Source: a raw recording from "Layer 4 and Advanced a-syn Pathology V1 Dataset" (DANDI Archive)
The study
Alpha-synuclein preformed fibrils, which seed Lewy-like aggregates, were injected into mouse primary visual cortex (V1), and neuronal calcium was imaged there in vivo: in layer 4 at 3-6 months, and in Thy1-jRGECO1a mice at 11-13 months.

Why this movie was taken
It is one of many runs collected to follow activity at an advanced stage; nobody chose it for what it shows. It is a spontaneous activity run in a live Thy1-jRGECO1a mouse, 11 months after injection; the file does not say whether of fibrils or control. Two-photon imaging of jRGECO1a, a red calcium indicator in excitatory neurons, brighter when they fire; it does not label aggregates. Left: fluorescence, fixed contrast. Right: the same field as rise above each pixel's 30th percentile in this clip, black 0% to white +46%; fine speckle is noise, embossed edges are tissue motion. 150 frames, 0 to 59.6 s, about 0.4 s apart, each averaging 4 raw frames (10 per second), then smoothed over neighbouring frames, so brief events are blurred. Rigidly aligned (largest shift 1 px); bleaching not corrected. Scale not recorded; view may be rotated or mirrored.

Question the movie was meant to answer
Does calcium fluorescence change in this field during spontaneous activity, and if so where, when and how often?

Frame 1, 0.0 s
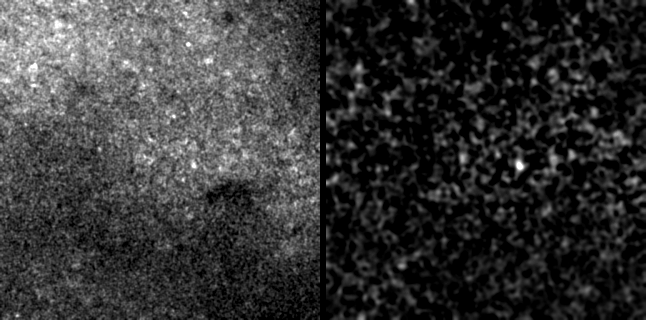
The tissue is the primary visual cortex of a live, aged mouse, where excitatory neurons make jRGECO1a. When such a neuron fires, voltage-gated channels admit calcium, and the indicator binds it and brightens; in Thy1-jRGECO1a mice the signal falls by half within about 0.1-0.2 s after a visual response ends [PMC6181368], so a glow lasting a second or more needs continued spiking. Without an imposed stimulus, recurrent, thalamic and arousal-related input drives the activity. In other work, cortex invaded by fibril-seeded alpha-synuclein was hyperactive and more synchronous nine months on [PMC8643497], but this animal's injection is not stated, so the run can only show how this patch behaves.

At the start most of the field is near its resting calcium level. The labelled tissue is a diffuse mesh of neurites dotted with small bright puncta and a few small rings, the shape expected of cell bodies when the indicator is kept out of the nucleus. The dim region and the darker notch are probably blood-vessel shadow or weakly labelled tissue. Steady puncta could be jRGECO1a gathered in lysosomes, known in these mice [PMC6181368], or lipofuscin.

One compact structure beside the notch is already well above its own baseline. It is probably a small soma slice or a thick neurite, caught during or just after firing. Its decay will test that; the surrounding speckle is mostly noise.

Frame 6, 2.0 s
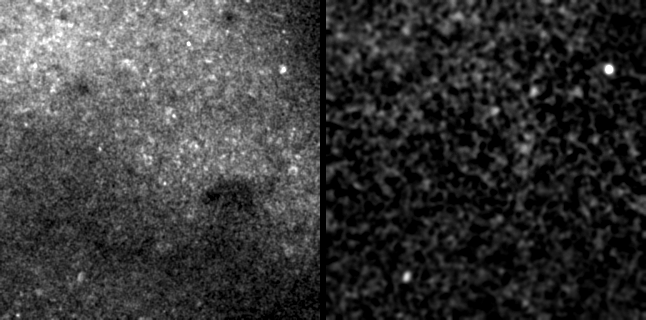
Calcium rises in a few isolated neurons at different times, and the best-labelled neuropil lifts faintly, by about 6%, around 2.0 s. The structure beside the notch stays high at 0.4 s, has lost about half its rise at 0.8 s and is near baseline by 1.2 s, which supports a calcium transient rather than a steady lysosome or lipofuscin.

By 0.8 s another structure, near the dim margin farther from the notch, has brightened abruptly. It stays at the +46% limit through 2.0 s. A single spike's signal should have faded by then, so repeated firing or prolonged calcium entry probably sustains it. The steady puncta across the tissue keep their contrast meanwhile, so movement into focus is unlikely.

A weaker site between these two peaks near 1.6 s and is already fading. By 2.0 s a fourth has risen in the shadowed tissue, so that region also contains responsive neurons. The active structures are compact and about twice as wide as the steady puncta, so thin soma slices or thick dendrites are more likely than single boutons. Their staggered timing suggests separately active neurons.

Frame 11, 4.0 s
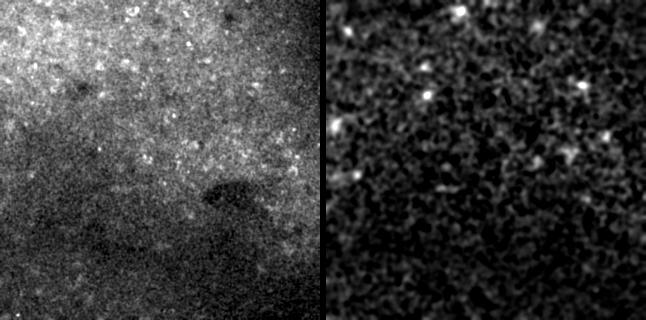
Activity shifts from isolated transients to a cluster of near-coincident ones. The two neurons active at 2.0 s return toward baseline: the shadowed one by 3.2 s, the long-lasting one mostly by 3.6 s. Its fall suggests spiking stopped and pumps caught up. A structure above the notch rises and fades between them, peaking around 2.8-3.2 s, and one beyond the notch rises modestly over the same second.

From 3.2 s, one neuron in the well-labelled tissue rises first, and by 4.0 s roughly ten scattered sites are elevated while the best-labelled neuropil lifts with them. Such clustering fits shared input, perhaps an arousal change or a recurrent burst, recruiting a scattered subset of neurons along with many of the surrounding axons and dendrites.

The fine pattern of rings and puncta stays in register through the rise, and the notch's ragged edge varies mainly with noise. A large shift in depth is therefore unlikely to have created the cluster, though a small one cannot be excluded. One active site looks ring-shaped, probably a slice through a soma with a dim nucleus.

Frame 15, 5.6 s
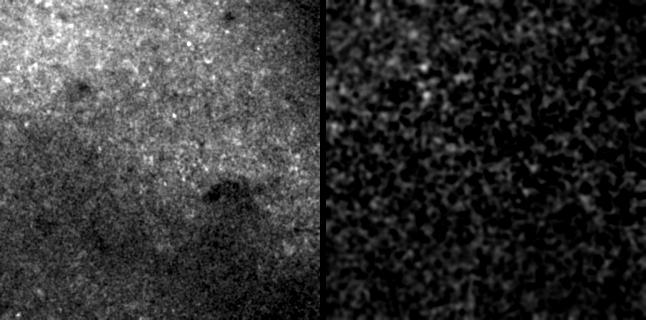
The shared burst winds down and the patch returns close to its baseline. The neurons on the notch side clear their calcium together at 4.4 s and are mostly gone by 4.8 s. Several bright structures and the small ring seen at 4.0 s fade from the fluorescence because they were active cells; the steady puncta and rings around them keep their positions and contrast, which argues against the brain having moved out of the plane.

The burst also changes place as it fades. The best-labelled neuropil keeps rising after the notch-side cells have dropped, reaches about 9% above its resting level at 4.8 s and then falls through 6.0 s. A regional rise and fall over about two seconds is what a wave of local axonal and dendritic activity would give, possibly with arousal.

Two neighbouring neurons near the small dark spot in the well-labelled tissue outlast the rest, near the scale limit to 5.2 s and fading by 5.6 s. They were probably driven longest by the same local activity.

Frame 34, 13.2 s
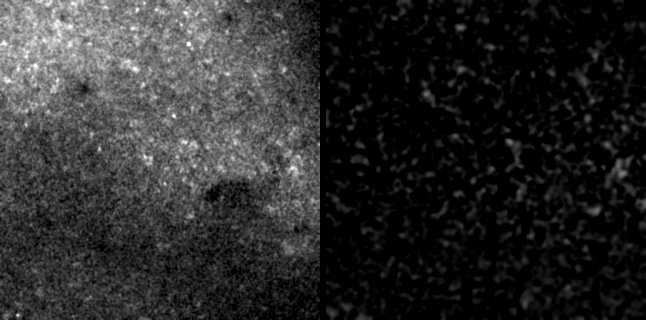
Firing keeps changing place, but one neuron proves to be a repeat firer. The patch is quiet at 6.8 s; at 8.0 s a structure beside the small dark spot is near its peak, and by 9.6 s it has given way to scattered sites, including one in the shadowed tissue. The neuron near the dim margin that was active from 0.8 to 2.8 s rises again at the same place, at the scale limit from 10.0 to 10.4 s and falling by 10.8 s.

At 10.8 s calcium rises again in one of the two neurons that outlasted the earlier burst, peaking at 11.2 s, while nearby neuropil lifts faintly.

The strongest event follows at 12.0 s: a horseshoe-shaped structure beyond the notch exceeds the +46% scale and shines in the fluorescence. It had risen weakly around 3 s. The open, dim centre suggests a soma slice with its nucleus unlabelled, so this is probably a cell body firing a spike burst. By 13.2 s only a faint patch remains, so most of the calcium has been cleared. The best-labelled neuropil has also sunk to one of its lowest levels while the fine structure is unchanged, so local synaptic and axonal activity has probably paused.

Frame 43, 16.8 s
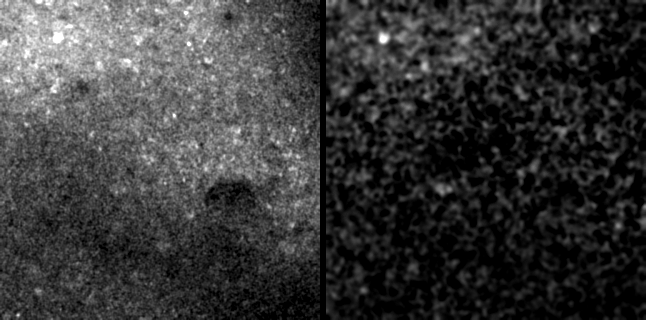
Calcium activity goes from one brief local transient to a stronger, broader rise. The patch stays quiet through 13.6 s, with only a weak streak near the small dark spot. A single compact structure beyond the notch, toward the dim margin, is high at 15.2 and 15.6 s, falling at 16.0 s and gone by 16.8 s. That course fits a short spike burst followed by calcium clearance.

Between 16.0 and 16.8 s, a compact structure in the best-labelled tissue passes the +46% limit and shines in the fluorescence as a broad, filled spot, wide enough to be a cell body. The surrounding neuropil lifts with it, to about 9% above resting, mostly in this region and hardly at all in the shadowed tissue. Many dendrites and axons are probably receiving shared input, perhaps with arousal, while one neuron fires strongly.

The steady puncta keep their contrast during the lift, and a shift in depth would not be expected to brighten only one part of the field. A local rise in activity is therefore the better reading, though the neuropil signal cannot be assigned to particular cells.

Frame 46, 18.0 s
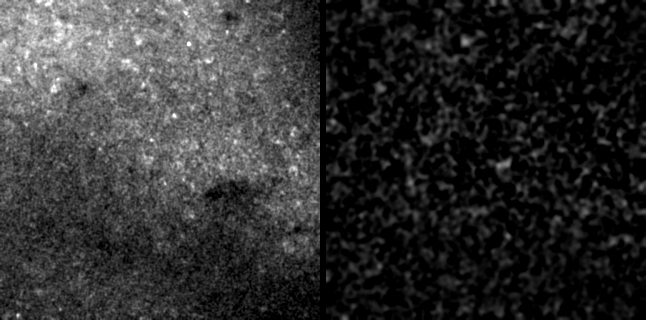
The patch settles back to its resting calcium level as firing and neuropil activity die away together. The strongly active neuron in the best-labelled tissue is already below its peak at 17.2 s and nearly lost in the background by 17.6 s, the fall expected when a spike burst ends and calcium is cleared.

The wider neuropil rise subsides more gradually. It is still most of its peak size at 17.2 s, about half by 17.6 s and nearly gone by 18.4 s, while the steady puncta and the small dark spot stay where they were. A smooth fall over more than a second is better explained by axonal and dendritic activity tailing off than by the brain slipping back to another plane, which would change the fine structure too.

A second structure in the same tissue stands out at 17.2 s and fades slowly through 18.0 s, probably another neuron, modestly recruited by the same input. A faint site above the notch at 18.0 s is too weak to interpret.

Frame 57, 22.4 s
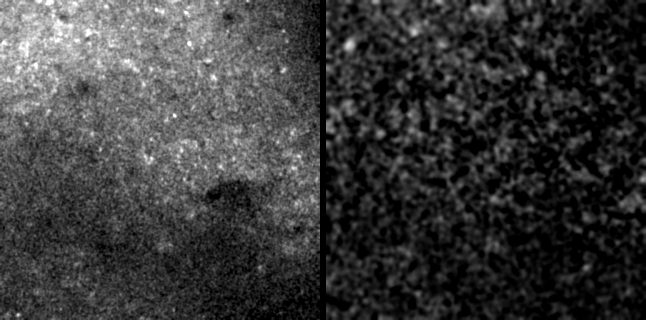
Two neurons now undergo the longest calcium rises of the last several seconds, while most of the patch stays near rest. The repeat firer near the dim margin rises for the third time: it is up at 19.2 s, at the +46% limit from 19.6 to 20.8 s, weakens at 21.6 s and is lost in the noise by 22.4 s. Holding the limit for more than a second needs sustained spiking, since the indicator alone would fade much faster. The earlier bursts began near 0.5 and 9.5 s, so this cell seems to fire about every ten seconds. The other neuron, at the edge of the best-labelled tissue, is at the limit from 20.0 to 20.8 s and fades by 21.6 s. Their overlap could reflect common input or chance.

Before them, around 19 s, two sites in the shadowed tissue rise briefly, the stronger one clearly; the weaker one lies where a transient occurred near 9.2 s.

By 22.4 s the neuropil of the best-labelled tissue lifts again, to about 7% above resting, much as at 16.8 s. The fine structure is unchanged, so this is probably a second spell of local neuropil activity.

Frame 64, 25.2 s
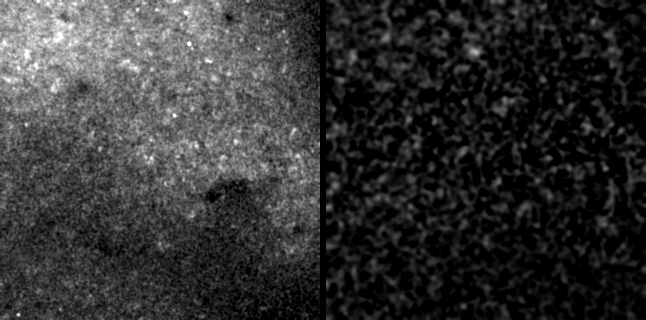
Two neurons in the best-labelled tissue fire together: both are rising at 22.4 s, peak at 22.8 s, weaken by 23.2 s and are gone by 24.0 s. One of them had risen near 10.4 s without the other, so they are more likely two cells sharing an input than branches of one. The surrounding neuropil is raised at the same time, peaking at 22.8 s, which fits the same shared drive. It then thins slowly and is still partly raised at 25.2 s, with the fine structure of the tissue unchanged, so a fading calcium signal explains it better than movement.

Activity then moves elsewhere. Two adjacent spots above the notch peak at 23.6-24.0 s and are nearly lost by 24.4 s, probably one short neurite or the rim of one soma slice. A weaker site beyond the notch is modestly raised around 24.4 s before falling by 24.8 s. By 25.2 s compact activity is near rest, except for one modest rise in the well-labelled tissue, still too recent to judge.

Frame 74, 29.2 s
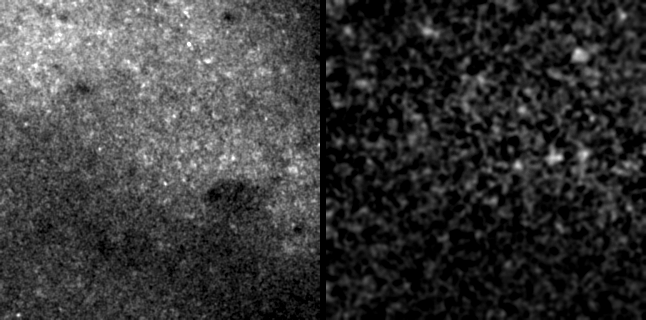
Firing continues mostly one neuron at a time until, by 29.2 s, several light up together. The modest rise left at 25.2 s is gone by 26.0 s, so it was brief and weak. A structure near the dim margin is raised at 26.0 and 26.4 s, while a looser patch nearby strengthens, then largely fades by 27.2 s. It may be several fine neurites sharing weak input.

The clearest event is a neuron in the well-labelled tissue, modest at 26.4 s, near the limit at 26.8-27.2 s and gone by 28.0 s. Another, above the notch, is raised from 27.6 to 28.8 s, fading at 29.2 s, as expected when pumps clear calcium after a run of spikes.

At 29.2 s, three sites just above the notch and one nearer the dim margin rise as the neuropil around them lifts, while the best-labelled tissue hardly changes. A rise confined to this side, with the puncta keeping their contrast, suggests shared local input to a small group of neurons. The brain begins to drift slightly sideways about now, so arousal or a movement of the animal may accompany the burst.

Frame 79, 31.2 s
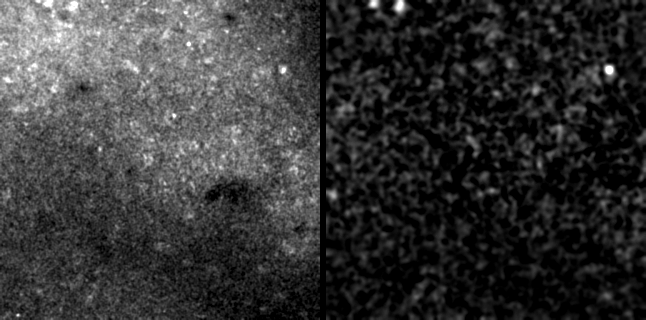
Strong, sustained firing is now confined to a few neurons while the rest of the patch returns toward rest. The repeat firer near the dim margin begins its fourth burst at 29.6 s, about ten seconds after its third, nears the +46% limit by 30.0 s and is still there at 31.2 s. The indicator would fade within a few tenths of a second after a single spike, so repeated spiking or prolonged calcium entry sustains it.

The cluster above the notch stays raised through 30.0 s and fades by 30.8 s, so its members fired for about a second and a half. One of them lies where the structure beside the notch was active at the opening, probably the same neuron again.

Two adjacent neurons in the best-labelled tissue, at the edge of the field, rise together at 30.8 s and are very strong by 31.2 s. One had fired alone near 20 s and the other near 27 s, so they are probably two cells that shared an input on this occasion, rather than parts of one.

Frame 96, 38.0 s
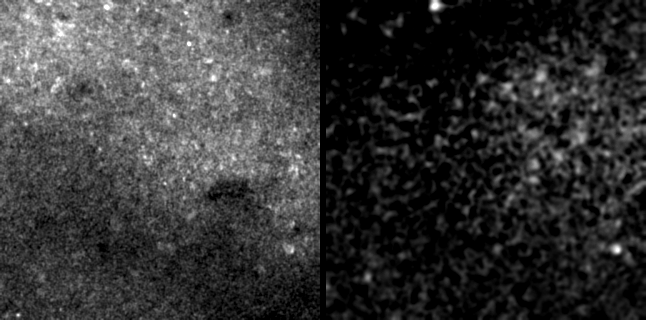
Firing stays scattered, and several neurons prove to be repeatedly active. The repeat firer near the dim margin loses about half its rise by 32.0 s and is nearly at baseline by 33 s; the two at the edge of the best-labelled tissue fall over the same second. Another cell in the best-labelled tissue, active near 10.4 and 22.8 s, then reaches the scale limit at 32.8-33.2 s and fades by 34.4 s, with a weaker neighbour beside the small dark spot lasting to 34 s.

The repeat firer starts a fifth burst at 34.8 s, only five seconds after its fourth began, and falls by 36.8 s. A neighbour farther along the margin and a neuron beside the small dark spot, also seen at 8.0 s, are high at the same time, perhaps sharing input.

By 38.0 s neuropil between the notch and the dim margin lifts by about 8%, while the best-labelled tissue falls slightly below its usual resting level. The fine structure is preserved and the fall began before the rise, so the two are probably separate changes in local activity, though a slight tilt of the brain is not excluded. Two compact sites, one beyond the notch and one at the field's edge, stand out strongly and are probably firing neurons.

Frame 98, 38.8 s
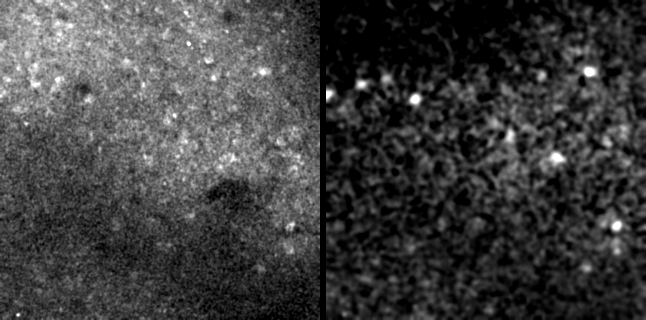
Several neurons light up within less than a second, on top of the strongest neuropil lift this side of the tissue has shown. One near the dim margin and one beside the small dark spot are already strong at 38.4 s, and both stay high at 38.8 s. A structure just above the notch builds more gradually and is strong by 38.8 s, as are sites at the far edge of the well-labelled tissue. Neuropil between the notch and the dim margin is about 10% above resting, and the shadowed tissue rises by about 7%. Many cells and fibres rising at once, while steady puncta stay in register, points to shared input such as arousal or a recurrent burst.

The site at the field's edge fades by 38.4 s and is nearly gone by 38.8 s. Beyond the notch, the earlier site weakens as its neighbour strengthens, so two neurons probably fire in turn. The best-labelled tissue stays slightly below its usual level until it starts to recover at 38.8 s, so the burst is regional rather than field-wide.

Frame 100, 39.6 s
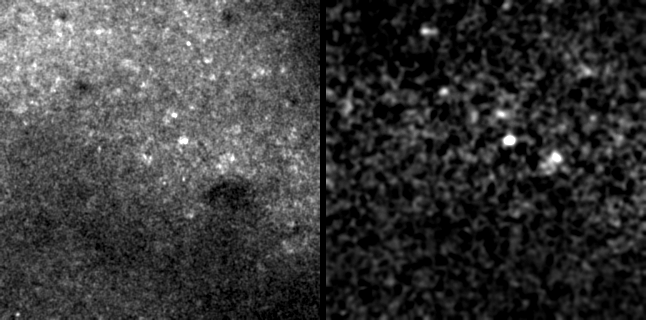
The regional burst subsides while firing passes to a newly active neuron. The best-labelled tissue is back at its usual level by 39.2 s, and the neuropil near the notch, still high then, has fallen by nearly half at 39.6 s. The neurons near the dim margin and beside the small dark spot weaken together: by 39.6 s the first is much reduced and the second nearly lost. That stepwise fall fits calcium clearance as the shared drive ends.

The structure just above the notch is at the limit at 39.2 and 39.6 s, along with a weaker adjoining patch. They may be parts of one soma slice or neurite.

Farther from the notch, toward the best-labelled tissue, a neuron grows from a clear rise at 38.8 s to the +46% limit by 39.2 s, and shines in the fluorescence at 39.6 s. The brain drifts slightly sideways over these frames, far too little to produce so strong a signal, so a spike burst is likely; its decay will test this.

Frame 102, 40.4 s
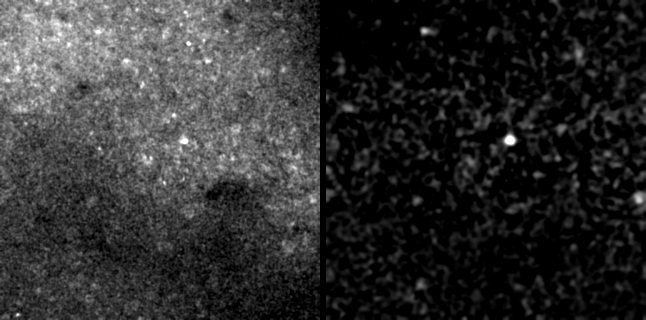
One neuron keeps firing while its neighbours clear their calcium. The structure that reached the +46% limit at 39.2 s holds there through 40.4 s and still shines in the fluorescence. Its signal would fade within a few tenths of a second after the last spike, so sustained spiking or prolonged calcium entry must be feeding it, although a clipped signal hides whether calcium is already falling.

The structure just above the notch drops sharply by 40.0 s and is nearly lost by 40.4 s, consistent with clearance after firing. A weaker site nearer the best-labelled tissue fades alongside it.

The wider neuropil falls back to its resting level, and the best-labelled tissue sinks again to about 5% below its usual one. The pattern of rings and puncta is little changed, so this is probably quiet neuropil after the burst rather than a new plane, though the slight sideways drift persists. A structure at the field's edge beyond the notch sharpens from a diffuse rise at 40.0 s. It rises while its surroundings fall, so modest firing is the likelier cause.

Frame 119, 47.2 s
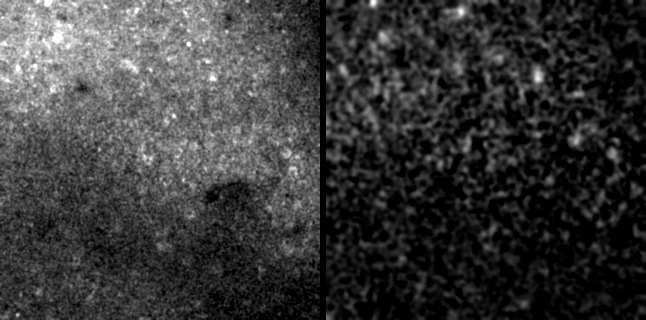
The long-active neuron stops firing and clears its calcium. It is at the scale limit at 40.4 s, half down by 41.2 s and close to its surroundings by 41.6 s, the decay expected after a spike burst.

Firing then moves. At 42.0 s the structure beside the notch that was active at the opening rises strongly again, with another just above the notch. The repeat firer near the dim margin makes its sixth burst, peaking at 42.8 s and mostly gone by 44.0 s. A second structure toward that margin peaks at 42.8 s, rises again at 44.0 s and is gone by 44.8 s, so the two were not active in lockstep. Above the notch, another neuron is high by 43.6 s, peaks at 44.0 s, shining in the fluorescence, and fades unevenly through 45.6 s, which suggests a few late spikes.

The neuropil is quietest around 44.8 s, a few sites rise by 46.0 s, and by 47.2 s the best-labelled neuropil lifts broadly with one strong neuron near the dim margin. Steady puncta and the small dark spot are unchanged, so shared input or arousal is the likelier cause.

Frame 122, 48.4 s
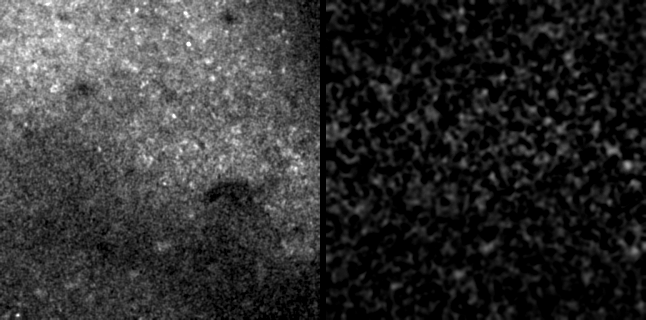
Firing passes from the dim margin to other scattered neurons, then the patch returns close to rest. The strong structure near the dim margin is fading by 47.6 s and weak by 48.0 s, as its calcium is cleared. A neuron at the field's edge in the well-labelled tissue peaks at 47.6 s, is still high at 48.0 s and drops by 48.4 s. One in the shadowed tissue rises at 47.6 s, stays bright at 48.0 s and is falling back by 48.4 s. It lies where transients occurred near 9.2 and 19 s, so this is a neuron that fires intermittently; its faint outline is present before and after.

The neuropil lift peaks at 47.6 s, about 8% above resting in the best-labelled tissue, thins at 48.0 s and is nearly gone by 48.8 s. That fall over about a second matches the earlier lifts, and the steady puncta keep their contrast, so it probably reports a spell of shared axonal and dendritic activity that ends. One modest site persists beyond the notch.

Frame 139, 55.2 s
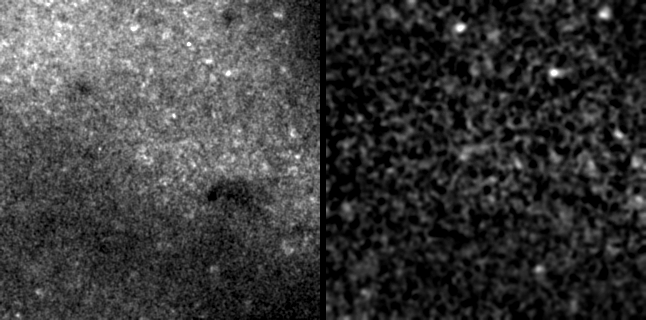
Firing comes in two separated clusters with near-rest between them, and several of the neurons are ones already seen. By 50.8 s a few in the best-labelled tissue rise strongly as the nearby neuropil lifts by about 7%, and all are lost by 52.0 s; one had fired near 22.8 and 33 s. Shared local input explains this well, since the fine structure is unchanged.

The shadowed neuron active at 48.0 s brightens again at the same place and is quiet by 52.0 s. The horseshoe-shaped cell beyond the notch, strongest at 12.0 s, is at the scale limit from 50.0 to 50.8 s, falls by 52.0 s and rises modestly again at 52.8 s. Its return with the same shape supports a real soma slice that fires repeatedly.

Near the dim margin, one neuron peaks at 54.0 s, dips at 54.8 s and recovers by 55.2 s, so it probably fires two bursts. Another toward that margin is high at 53.2-54.0 s. Two more in the well-labelled tissue are very strong by 55.2 s. The neuropil lifts widely then, and steady puncta dull slightly, so a small movement may contribute to this last rise; the decay of the strong sites will test this.

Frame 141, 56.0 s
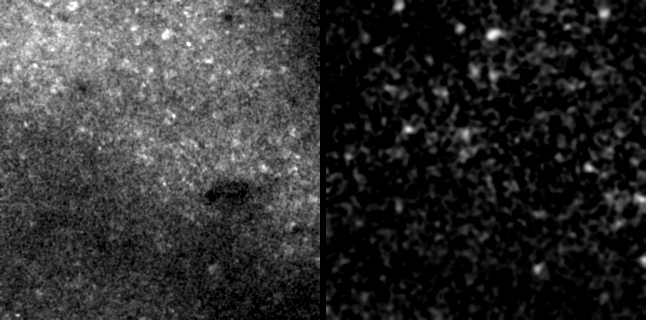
Firing passes from the two strong neurons in the well-labelled tissue to a neighbour, while one near the dim margin finishes a second burst. The strong structure nearer the notch falls by about half at 55.6 s and is weak by 56.0 s, so calcium is being cleared after a brief burst. The other holds through 55.6 s and is well down by 56.0 s.

Close to it, another compact structure, wide enough to be a soma slice, rises by 55.6 s and is near the scale limit and shining in the fluorescence by 56.0 s. It strengthens while its surroundings dim, so a spike burst is likely. The neuron near the dim margin peaks again at 55.6 s and is falling by 56.0 s, which fits two runs of spikes about a second and a half apart.

The neuropil lift thins widely over the same frames, as neuropil activity tailing off would do. Steady puncta remain slightly dull after the lift has gone, so a small shift in depth may also be present, the clearest hint of movement in this run. A site in the shadowed tissue below the notch stays modestly raised.

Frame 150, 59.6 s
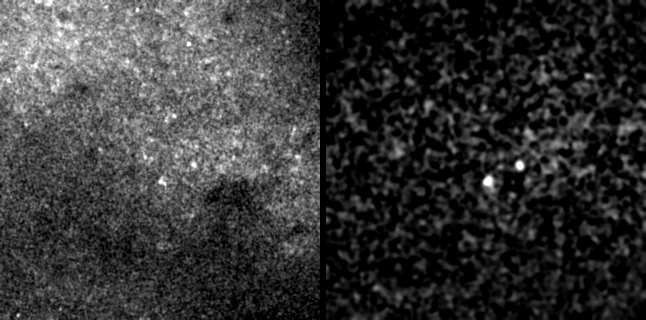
Firing ends in one long-active neuron, and after near-rest two others switch on together as the run closes. The structure that neared the scale limit at 56.0 s stays high through 57.6 s and is nearly lost by 58.4 s. That supports repeated spiking followed by calcium clearance. The sites near the dim margin and in the shadowed tissue have fallen by 56.8 s. One at the field's edge in the well-labelled tissue, which also fired near 20 and 31 s, is at the limit then and half down at 57.2 s.

Two structures on the shadowed side of the notch rise at 59.2 s, and by 59.6 s both reach the +46% limit and shine in the fluorescence. The one nearer the notch is the site that was active at the opening and again near 42 s, without this partner, so two neurons sharing an input are more likely than branches of one. Nearby neuropil lifts slightly; the clip ends before their decay, and its last frame is less smoothed, so its noise is greater.

Overall, activity came in brief, scattered bursts with regional lifts of the neuropil, and a subset of neurons fired again and again.

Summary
In this patch of aged mouse V1, excitatory neurons admit calcium when they spike. jRGECO1a brightens as it binds that calcium, then dims as pumps and buffers clear it, halving within about 0.1-0.2 s in Thy1 lines [PMC6181368]. Compact structures, probably soma slices or thick dendrites, rose one or a few at a time. They are about twice as wide as the steady puncta, and one is a clear horseshoe that fired at 12.0 and 50.0-50.8 s.

Most rises lasted about 1.2-2.4 s, including blur from frame smoothing, so bursts rather than single spikes probably made them. The strongest repeat firer, near the dim margin, burst six times, peaking near 1.6, 10.0, 20.0, 30.8, 35.2 and 42.8 s. Another long burst, in the well-labelled tissue, held from 39.2 to 40.4 s and ended by 41.6 s.

Several sites rose together at 4.0, 29.2, 38.8 and 55.2 s, and neuropil lifted regionally by about 6-10% near 4.8, 16.8, 22.8, 38.8, 47.6 and 50.8 s. The steady puncta kept at least nine-tenths of their contrast throughout; in another run of this mouse, episodes of evident depth shift cut it to about a third. Movement therefore explains little here, except perhaps near 55-57 s. Two neurons were rising strongly when the clip ended.

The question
Yes. Calcium fluorescence changes clearly, in compact sites and in regional neuropil. About 120 rises reached +35% at about 74 sites, roughly two per second, with no more than 3.6 s between peaks; about 35% of these sites did so more than once. They lay through the well-labelled tissue, near the dim margin and around the notch, with fewer in the shadowed tissue. The best evidence is the repeat firer and the horseshoe cell, which rose, decayed and returned in place.

These counts depend on the threshold, and smoothing blurs or hides brief events. Neuropil lifts cannot be assigned to cells, and a small movement or other slow signal may add to them. In other work, fibril-seeded cortex was more active and synchronous [PMC8643497], but with the injection unstated nothing here can be attributed to alpha-synuclein.

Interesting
1. The repeat firer's peaks are about 5-11 s apart, and the first four are spaced by 8-11 s. Rhythmic input or an intrinsic bursting tendency could explain that. Confidence that one cell returns is high; six bursts are too few to call it rhythmic. Longer runs with pupil and movement recording would test it.

2. Neuropil lifts are regional: the best-labelled tissue rises at 4.8 and 16.8 s, but the opposite side at 38.8 s while the best-labelled tissue dips. Local waves of axonal activity are likely, with confidence moderate, since a slight tilt is hard to exclude. A calcium-insensitive structural label would separate them.

3. A few puncta stay bright without rising. They may be jRGECO1a gathered in lysosomes, known for this indicator [PMC4846379], or lipofuscin. Confidence that they are steady is high, but their identity is a guess. Spectral imaging, including unlabelled littermates, and later staining for a lysosomal marker and phosphorylated alpha-synuclein could identify them.

